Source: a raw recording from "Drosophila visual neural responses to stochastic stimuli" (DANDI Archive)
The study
The authors image neurons of the motion-detection circuit in the optic lobe of living fruit flies during visual stimulation, and alter ion channel expression in single cell types to ask how the timing of inputs to the direction-selective T4 and T5 cells relates to the speed tuning of motion detection. Mi1 neurons are excitatory medulla inputs to T4.

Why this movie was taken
It is one of many recordings of Mi1 and comes from a female control fly with no manipulation listed (Mi1_GC6f); other flies in the collection carry potassium channel manipulations in Mi1. The single panel shows two-photon fluorescence (930 nm excitation) of GCaMP6f in Mi1, brighter when calcium rises. The clip covers 0 to 59.69 s in 195 frames, each the average of 4 raw frames at a stated 13 Hz (about 0.31 s per frame), so faster changes are blurred. It is a mid-session excerpt (raw frames 5057-5836 of 10105), not chosen for its content. Which stimulus was shown, and when, is not stored. Stored frames appear already motion-corrected, so jumps or black margins may occur; bleaching was not corrected. Horizontal stripes or uniform background flicker are probably stray stimulus light. Contrast is fixed, with 1 px smoothing and 2x enlargement. Scale is not recorded; the picture may be rotated or mirrored.

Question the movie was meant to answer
How does calcium in Mi1 neurons of a control fly vary over time during a visual stimulation session, if it does, and where in the field?

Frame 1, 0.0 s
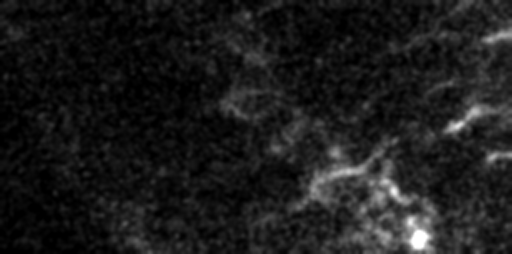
Mi1 neurons relay brightness increments through the fly's ON motion pathway. From other work, each medulla column holds one Mi1, with a cell body in the outer cortex and a neurite running inward that branches mainly in layers M1, M5 and M9/10. L1 releases glutamate in the dark, which inhibits Mi1 largely through chloride channels. Light hyperpolarizes L1 and lifts that inhibition, so Mi1 depolarizes, calcium enters through voltage-gated channels, and its terminals release acetylcholine onto T4 dendrites in M10. GABA receptors also shape the ON response, and removing the glutamate channel from Mi1 alone does not abolish it (PMC6845231), so L1 is the main input but not the whole mechanism. Potassium channels help set how fast this response rises and decays, which is why the study alters them; this control fly shows the unmanipulated state. GCaMP6f reports the calcium, smoothed by its own kinetics and the frame averaging.

At the start, Mi1 signal is concentrated in a few thin, bent neurites, a knotted, branching cluster beside them and one intense spot, while much of the field is near background. The cluster is probably arbor or varicosities, and the faint rings within the same band are probably curled branches rather than cell bodies, which lie outside the arbor layers. One frame cannot separate high calcium from dense indicator or thick processes in the focal plane, so the bright spot is not yet evidence of activity.

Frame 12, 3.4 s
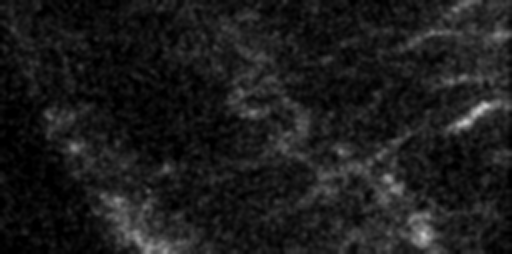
Mi1 arbors at one end of the nearer band lose signal while a second band across a dark gap gains it. By 3.4 s the knotted arbor and intense spot fall to about half their starting signal, unevenly and with partial recoveries. The second band, faint at first, brightens and lengthens, mostly in the last step. Branch outlines also blur and sharpen within about half a second, far too fast for remodelling, so some brain movement in depth is likely.

The opposite changes need not be movement, however. Thin neurites cross the gap obliquely, so the visible part of the second band belongs to other columns than the spot and could be responding to a different part of the visual field.

In other flies of this collection, cell bodies lie just beyond the matching band, and some send a neurite into it. The second band is therefore probably the distal arbor in M1, the nearer band M5, and the bright axons on its other side run on toward M9/10 outside the view. L1 delivers glutamate to Mi1 in M1 and M5 (PMC6845231), so both visible bands would be input layers. The ring in the nearer band opens into a C-shaped curl, as a bent branch would.

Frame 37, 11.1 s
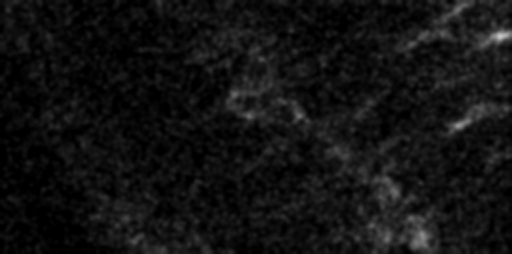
Mi1 signal declines slowly through this interval, broken by brief shared rises that are the best calcium candidates so far. The intense spot and its beaded neighbours keep fading, and the field is dim by 11.1 s. Against this, the second band strengthens around 5.2 s, and at 8.3 s the loop, the band beside it and the second band all jump within one frame. The loop appears with a bright, recognisable C outline, and much of the gain is gone by about 0.6 s later. Release from L1 inhibition across neighbouring columns could admit calcium in both layers at once, and GCaMP6f is fast enough to report most of that fall. A momentary return of the tissue to focus could produce the same shared jump.

The loop brightens again alone at 9.8 s, while the second band stays dim, so the two are not tied rigidly together.

Around 4.6 and 7.4 s, several roughly parallel neurites appear together on the far side of the nearer band, as expected if neighbouring Mi1 cells each have an axon in their own column. A short, straight process replaces part of the curl in these views, which points to small shifts in depth as well.

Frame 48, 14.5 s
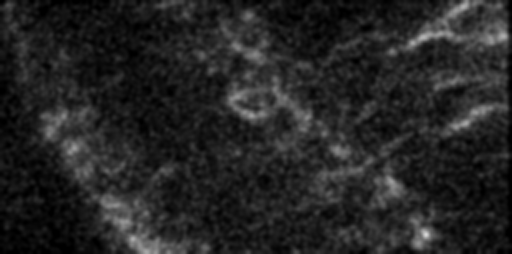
Mi1 neurons recover from their dimmest state so far and enter a bright phase that reaches both arbor bands, one group of columns after another. Most structures are faint at 11.7 s. The intense spot and beaded arbor recover first, from about 12.3 s, and peak at 12.9 to 13.2 s with the loop; the axons strengthen from 12.9 s. The second band is still weak then, but climbs steadily and is long and bright by 14.5 s, after the spot has weakened.

A brightness increment would relieve L1 inhibition and raise calcium throughout Mi1. The spot and the visible second band belong to different columns, so their different peaks could reflect local differences in the light reaching each column as well as tilt. Movement is still present, since at 11.7 s the loop region looks like a distorted pair of rings and one step later resembles its usual shape.

From 12.9 s, one axon can be followed through the nearer band into the dark gap, supporting a columnar neurite that branches in one layer and continues to another. The loop looks nearly closed at 14.5 s, so the C shape is probably a partial view.

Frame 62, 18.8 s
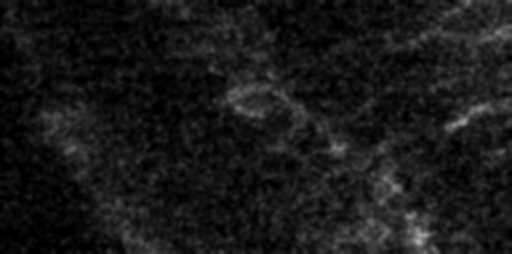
Mi1 neurons hold a bright phase in axons and both arbor bands for about three seconds, the strongest shared rise so far, and then lose it. From 14.5 to 16.9 s the axons, loop, short branch and nearer band strengthen largely in place with recognisable outlines, peaking at 16.0 s and again at 16.9 s after a brief dip at 16.6 s. The second band has already reached its bright level by 14.5 s and stays there, so both layers are high together. Sustained release from L1 inhibition across several columns would do this, and would keep calcium high for as long as the light lasted.

The intense spot follows a somewhat different course, weaker at 16.0 s but strong again at 16.9 s, so its columns may be driven differently.

From 17.2 s the signal falls unevenly. The loop nearly disappears at 17.8 s and flares at 18.2 to 18.5 s as the second band also partly recovers. By 18.8 s most arbors and axons are dim, which return of L1 inhibition could explain. One axon segment stays bright without its continuation into the band, so a change in depth may add to the loss.

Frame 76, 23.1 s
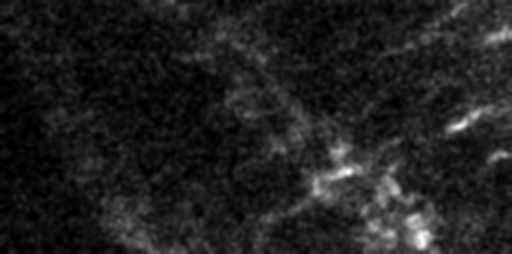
Mi1 neurons now raise signal in one stretch of the nearer band while columns farther along stay dim, a good candidate for calcium entry in a local group of columns. Most arbors first fade, with both bands near their dimmest at 20.9 s, while one axon segment stays comparatively bright. The loop briefly recovers at 21.5 s. Between 21.5 and 22.5 s the short branch and the arbor beside it brighten strongly, joined by the bead next to them; the intense spot and its beaded arbor follow over the next half second. All are still bright at 23.1 s.

Mi1 columns are retinotopic, so light reaching part of the visual field could lift L1 inhibition there alone. The loop, farther along the band, weakens over the same second, and a neurite extending from the branch into the dark gap comes into view, so tilt could also bring one stretch of arbor into focus while losing another. The second band recovers only weakly, but this is not a test of the local response: the neurite from the short branch slants across the gap toward a part of that band outside the view.

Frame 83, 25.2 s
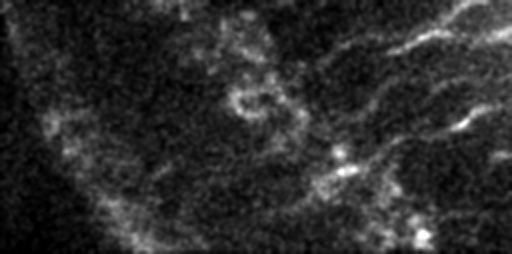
Mi1 neurons build a rise that spans axons and both arbor bands, making a shared calcium increase more plausible than before. The short branch falls sharply between 23.4 and 23.7 s, about as fast as GCaMP6f could report, but keeps part of its gain, and the loop's brief flare at 23.4 s ends with it. The second band climbs from about 23.4 s, several axons strengthen from 24.3 s, and by 25.2 s the loop, short branch and second band are all much brighter. Release from L1 inhibition across many columns could do this.

The timing supports a driven response. Bright phases of the second band began near 3.4, 13.8 and now about 24 s, close to ten seconds apart, and the outer bands of some other flies in this collection alternate at the same pace. A repeated visual stimulus is the simplest shared cause, although its timing is not stored.

Some movement remains: the beaded arbor nearer the spot weakens in the last step, and the loop changes outline. The persistently bright axon segment now runs continuously into the short branch, so they are probably one Mi1 neurite.

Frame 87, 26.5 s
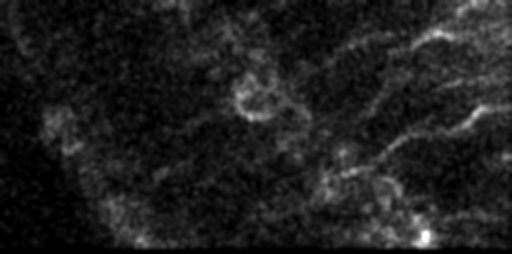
Mi1 axons and both arbor bands hold their shared rise for about a second and then fall together, which strengthens the case for a common calcium response. From 25.2 to 26.2 s the loop, second band and axons stay bright with only a shallow dip at 25.8 s, and the short branch weakens and partly recovers. At 26.5 s the loop, short branch, second band and axons all drop within one step. Returning L1 inhibition would close calcium channels in many columns at once, although a loss this abrupt could also include movement during the averaged frames.

The axon feeding the short branch dims too, but remains visible as a thin, nearly even line into the band. Its arbor fades more than the axon does, perhaps because more of this neurite now lies in the focal plane. The dark margin at the edge of the view also indicates realignment for tissue motion.

The loop closes at 26.2 s, joined to a thin process running along the band, then looks subdivided at 26.5 s. It is therefore probably several overlapping arbor branches rather than one curved branch.

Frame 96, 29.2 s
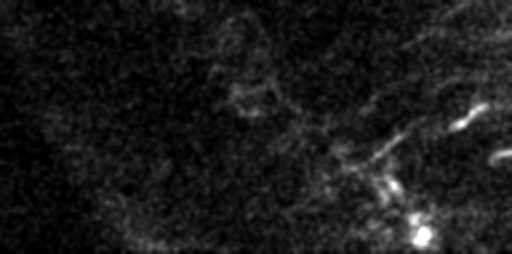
Mi1 arbors now diverge: varicosities around the intense spot gain signal and keep it, while the loop, second band and most axons make one more shared rise and then fade. The spot and beaded arbor beside it strengthen by 27.7 s and stay bright through 29.2 s, as does a short axon segment beyond the long one that first appears as a faint dot. Sustained depolarization of those columns could do this, and arbor and axon gaining together is what one would expect of whole Mi1 cells, but tissue drifting into focus is also possible.

By 28.3 s, the loop and both bands brighten together, as shared release from L1 inhibition could produce. The second band regains the hooked outline it had at 26.5 s. Its gain is lost by 28.9 s, ending a bright phase of about four to five seconds there.

The long axon keeps a bright far segment, and its near stretch stays visible as a sharp, straight line while the short branch it feeds fades. Axon and arbor therefore differ even along one neurite, through either local calcium or depth.

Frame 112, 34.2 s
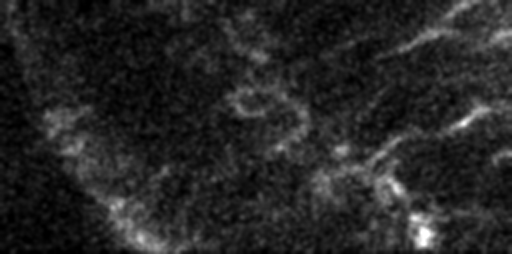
Mi1 columns at the spot end of the nearer band stay strongly active or in focus for several seconds while the loop and second band are dim, and then the second band switches back on. Through 32.6 s the intense spot, its varicosities and the long axon remain bright apart from a dip in the beaded arbor at 30.8 s; the loop flares at 30.2 s and is nearly lost by 31.7 s. Between 33.2 and 34.2 s the second band, loop and several axons brighten in place as the spot, beaded arbor and curved axon segment weaken moderately.

The second band's return comes about ten seconds after its last onset, as it did before, so release from L1 inhibition by a repeated stimulus explains it better than irregular tilt. The spot does not share that rhythm, perhaps because its columns view another part of the stimulus, or because that end of the tissue moves differently.

The long axon becomes continuous with its near stretch at 32.6 s, supporting one neurite. The second band now has a crisp far border with little Mi1 signal beyond it, as expected at the outer edge of the medulla, where M1 meets the cell-body cortex.

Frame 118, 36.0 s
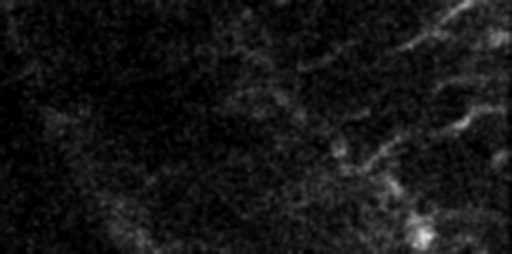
Mi1 arbors reach a shared peak in both bands and then lose signal together with their axons. Between 34.2 and 34.8 s the loop and the short branch brighten in place while the second band holds its bright level. Release from L1 inhibition would admit calcium in both layers, making this one of the better response candidates. The loop then fades over about a second, a decay GCaMP6f could follow.

The fall is stepwise. The second band, spot and axons drop together at 35.1 s; the second band partly recovers at 35.4 s and several axons by 35.7 s. By 36.0 s the loop, short branch and second band are nearly lost and the axons have also lost much of their signal. A single calcium decay would not produce the rebound, so movement or a second, weaker depolarization is superimposed. The hooked branch beside the loop also blurs, sharpens and gives way to a straighter process.

The intense spot, the long axon and another axon stretch remain visible at 36.0 s because they started brighter or lie better in the plane, so their persistence is not evidence that axons were spared.

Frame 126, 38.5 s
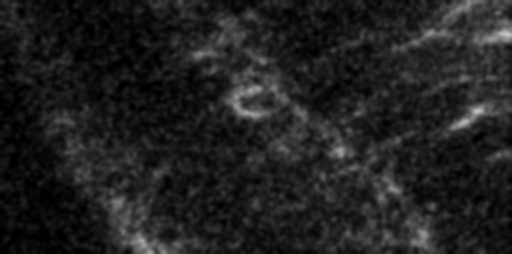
Mi1 neurons produce two brief rises against a low background, the second without the spot. At 36.3 s little but the spot and some axons remains. At 36.6 s the axons, short branch, intense spot and the bead beside the branch all strengthen in one step, so arbors at that end rise with the axons rather than after them. The loop and second band join at 37.2 s, and most structures fall at 37.5 s. Release from L1 inhibition could do this, with GCaMP6f fast enough to report much of it. The lag between columns is too long to be spread of depolarization within one Mi1 cell, which should take milliseconds; it could reflect local stimulus timing or refocusing at different depths.

By 38.2 to 38.5 s the loop is bright and its outline fills in, the second band partly recovers, and the spot has weakened. The long axon's near stretch fades beside a still-bright far segment, and a neighbouring axon sharpens at 38.2 s and then weakens. Those mismatches suggest movement superimposed on any calcium change.

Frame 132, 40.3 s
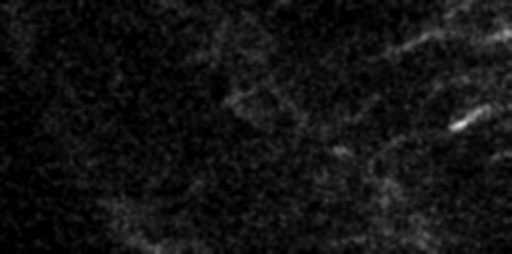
Mi1 neurons lose signal in both bands together, a candidate for a shared calcium fall. The loop and second band drop steeply between 38.5 and 38.8 s, along with the short branch and several axons and with the loop still recognisable in place, then fade more slowly and are weak by 40.3 s. If L1 resumed inhibiting Mi1, calcium channels would close and extrusion would lower arbor calcium at a rate GCaMP6f could follow. The long axon's far segment stays bright throughout, which could mean that it has dense indicator or changes less than the arbors.

The second band is now back near the dim level it showed around 11, 20 and 31 s, so its alternation of bright and dim phases continues.

Depth motion is still superimposed. The loop shortens into a rounder C by 39.4 s and is nearly shapeless at the end. The long axon's near stretch reaches the band at 39.4 to 39.7 s, beside a thin process running toward the gap, fades at 40.0 s and returns as a curved segment. These changes are too fast for remodelling, so defocus could also cause part of the arbor loss.

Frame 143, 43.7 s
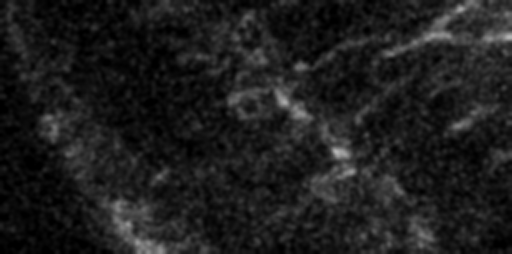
Mi1 arbors produce one brief shared rise and then begin another bright phase in both bands, while the columns of the intense spot stay quiet. Between 41.5 and 41.8 s the loop, the nearer band on both sides of it and the lower second band brighten largely in place, while the long axon's far segment changes less; about half of this is gone by 42.5 s. From 43.1 s the nearer band between loop and short branch, the bead beside that branch and the second band climb together, and all are bright by 43.7 s. Two neighbouring axons can be followed toward the band, one meeting it at a bead.

This onset again follows the previous one by about ten seconds, with both input layers and their axons rising together. Release from L1 inhibition by a repeated stimulus fits that well.

The intense spot remains near its weakest level of the clip, and the long axon's far segment fades over two seconds. Their columns could be receiving a different stimulus, or that side of the tissue could be leaving focus, so the segment's earlier steadiness does not prove stable calcium.

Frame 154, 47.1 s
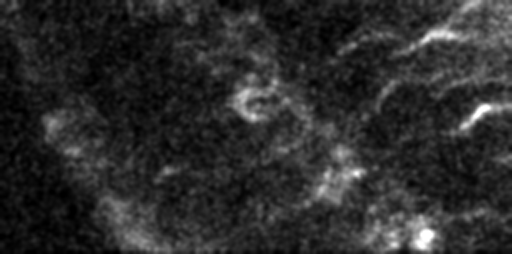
Mi1 neurons keep a bright phase going in both bands, and the columns of the intense spot join it late. At 44.0 to 44.6 s the nearer band from loop to short branch, its bead, the second band and several axons are all high, as sustained release from L1 inhibition could produce. The spot is weak then, still modest at 44.9 s, and intense by 47.1 s, with the long axon's far segment strengthening in parallel. Arbor and axon rising together suggests whole Mi1 cells in those columns gaining calcium, although the axon just beyond appears by 45.2 s and fades at 47.1 s, so drift into focus probably contributes.

Other exchanges also favour superimposed movement: at 44.9 s the axons blur as the loop brightens, then at 45.5 s they sharpen while the loop and second band fade. At 45.8 s both bands recover, and after another dip the loop is very bright at 47.1 s but compact, and the band beside it looks blurred.

Around 45.5 s, the long axon's near stretch, the short branch and a process into the gap line up, supporting one Mi1 neurite crossing this layer.

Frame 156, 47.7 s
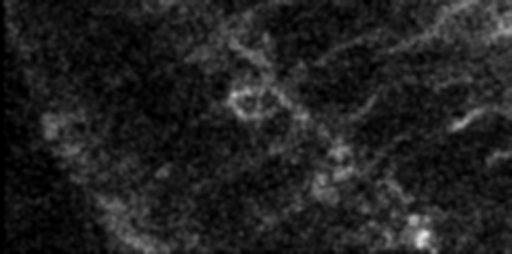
Mi1 axons and nearer-band arbors lose signal together in the last step, a plausible but brief calcium fall within a bright phase. Between 47.1 and 47.4 s the changes look mechanical: the loop closes from a C into a ring, the long axon's faint near stretch, short branch and process into the gap line up again as at 45.5 s, and a neighbouring axon's brightest stretch shifts along its length.

By 47.7 s the axons, loop, short branch and intense spot have all dimmed, many with recognisable outlines. If L1 resumed inhibiting Mi1, calcium entry would stop across columns, and GCaMP6f could report much of this drop, though it is fast. However, the second band loses less and remains bright, and the short branch breaks into beads as the dark margin shows realignment. A small depth shift, or movement during the averaged frames, could therefore produce the same loss.

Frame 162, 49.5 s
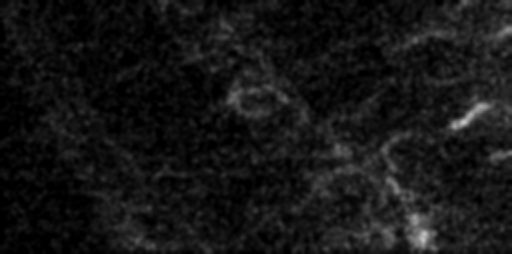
Mi1 arbors give another rise across both bands, then lose signal over about a second as a bright phase of roughly five seconds ends. From 47.7 to 48.3 s the loop, the varicosities beside the short branch, the second band and several axons strengthen, so the drop at 47.7 s was too short-lived to indicate renewed, sustained L1 inhibition. The second band then falls steeply by 48.6 s, the loop more slowly, and both are faint by 49.5 s. This longer loss is a better candidate for returning L1 inhibition, with calcium extrusion at a pace GCaMP6f could follow.

The long axon's far segment rises by 48.3 s and keeps most of that signal as the arbors fade, so its calcium may fall more slowly or it may remain better focused. The loop passes from ring to C and back to a faint ring, which points to tilt or depth motion.

At 48.9 s that axon's near stretch briefly reaches the short branch. By 49.5 s a curved process instead appears near its end and runs to the intense spot, either a side branch or a neighbouring Mi1 neurite newly in focus.

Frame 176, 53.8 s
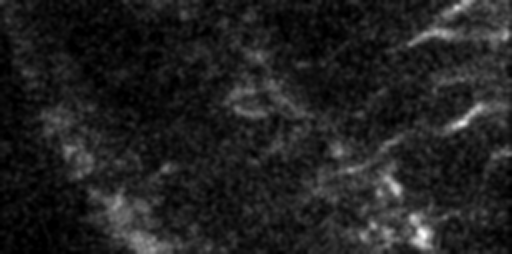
Mi1 columns near the intense spot gain signal while the second band is in its dim phase, and then the second band returns. From 50.2 to 50.8 s and again from 51.7 to 52.9 s, the long axon, beaded arbor and intense spot brighten largely in place, with a small rise in the loop. Axon and arbor rising together could reflect calcium entry in those few columns. The visible second band stays dim, but it belongs to other columns and so does not argue against a local response; sharper focus at that end remains possible. The loop and the axon's far segment dim by 53.2 s while the spot stays bright.

By 53.8 s the second band, loop and neighbouring axons are much stronger, while the spot does not gain. This is the sixth time the second band has brightened, again about ten seconds after its last onset, as expected if a repeated stimulus lifts L1 inhibition.

The long axon's near stretch now runs into the short branch, supporting one neurite. The curved process at 49.5 s was gone by 50.2 s, so it was probably overlapping or adjacent neurites rather than a side branch.

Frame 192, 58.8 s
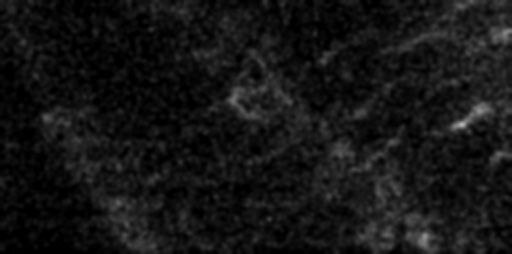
Mi1 neurons hold a bright phase in the second band from about 54 to 58.5 s, with a shared peak across both bands and the axons in its middle. At 55.4 s the nearer band blurs and weakens and the loop is a clear C. From 56.3 s the axons and nearer-band varicosities strengthen, and by 56.6 to 56.9 s the loop, short branch, axons and second band are all high together. Release from L1 inhibition across many columns could raise calcium in both input layers this way.

The peak is short: the loop, short branch and second band drop by 57.2 s, and the long axon's far segment dims while neighbouring axons stay brighter. The row of varicosities along the nearer band remains distinct as the loop becomes a fainter ring, so some change of depth is likely.

The loop flares again at 58.5 s, then arbors and most axons dim together at 58.8 s while the long axon's far segment changes little. Returning L1 inhibition would explain the shared fall, and its timing matches the end of earlier bright phases, but the steady axon shows that the fall was not equal everywhere.

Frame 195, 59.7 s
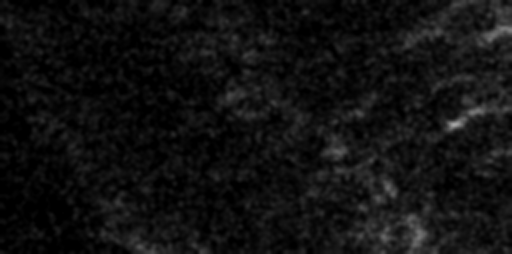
Mi1 neurons end the clip in a dim phase, after one small rise. At 59.1 s the loop, the band beside it and several axons strengthen slightly, as brief release from L1 inhibition could produce, while the second band does not change. A thin process appears in the gap, so depth motion contributes. By 59.7 s the loop and axons have dropped and the second band has faded further; the long axon, though dimmer, stays distinct.

The intense spot opens into a curved branch at 59.4 s and a ring of varicosities at 59.7 s, so it is probably part of an overlapping arbor cluster rather than one compact varicosity.

Over the minute, the second band, the nearer band away from the spot and most axons alternated between bright and dim phases about every ten seconds. That regularity fits calcium responses to a repeated stimulus. Faster shared fluctuations and movement were superimposed, and the columns at the spot end followed a different course, so single rises and falls cannot be assigned with confidence.

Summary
Mi1 neurons carry brightness increments to T4. From other work, light relieves L1's glutamatergic inhibition, with GABAergic inputs also contributing (PMC6845231); Mi1 then depolarizes, calcium enters, and its terminals release acetylcholine. Here GCaMP6f showed columnar Mi1 axons meeting a nearer arbor band, with some neurites continuing to a second. In other flies of the collection, cell bodies lie beyond the matching second band and some send neurites into it, so it is probably M1, the nearer band M5, and the M9/10 terminals lie outside the view.

The main event was a slow rhythm. The second band brightened about every ten seconds, weakly near 3.4 s and strongly from about 13.8, 24.3, 33.5, 43.7 and 54.2 s. The strong phases lasted roughly two to five seconds, with dim phases between. The nearer band away from the intense spot and most axons rose and fell with it.

Faster changes, often within one or two frames, were superimposed across many structures. Some altered branch outlines too quickly for growth, so the tissue was also moving. The columns around the intense spot followed another course, strongest at about 28 to 34 s.

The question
Yes, probably. Mi1 signal varies in axons and both bands, and its slow part repeats at about ten seconds (autocorrelation about 0.8 at 9.8 s in the second band). Two observations favour calcium over focus as the main cause of this slow part: the loop and its neighbourhood keep nearly the same outline in bright and dim phases, and arbor bands of some other flies, including a slowpoke RNAi fly, alternate at 10.2 to 10.5 s. Another control showed no such rhythm. The background outside the arbors changes far less, so stray stimulus light is not enough. A repeated visual stimulus, perhaps some five seconds of light and five of dark, would explain this, but stimulus times are not stored and rhythmic movement is not excluded. Individual rises lasting under a second remain uncertain.

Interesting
1. Columns at the spot end did not follow the ten-second rhythm, although their axon, beaded arbor and spot varied together. They may view a different part of the stimulus, or that end of the tissue may tilt. Low to moderate confidence. Test: map receptive fields column by column while imaging a calcium-insensitive red marker.

2. Fast fluctuations were shared across bands and axons, even in the gap between bands, and were almost absent in one very stable control. Brain movement in depth is the likelier cause, but rapid stimulus changes could do the same. Moderate confidence. Test: align raw frames to stimulus times and correct depth with the red marker.

3. The loop and intense spot probably contain overlapping arbor branches: the loop shifted between C and ring, and the spot became a ring of varicosities at 59.7 s. Neighbouring columns may therefore mix in one region of interest. Moderate confidence. Test: sparse labelling with local light stimuli.

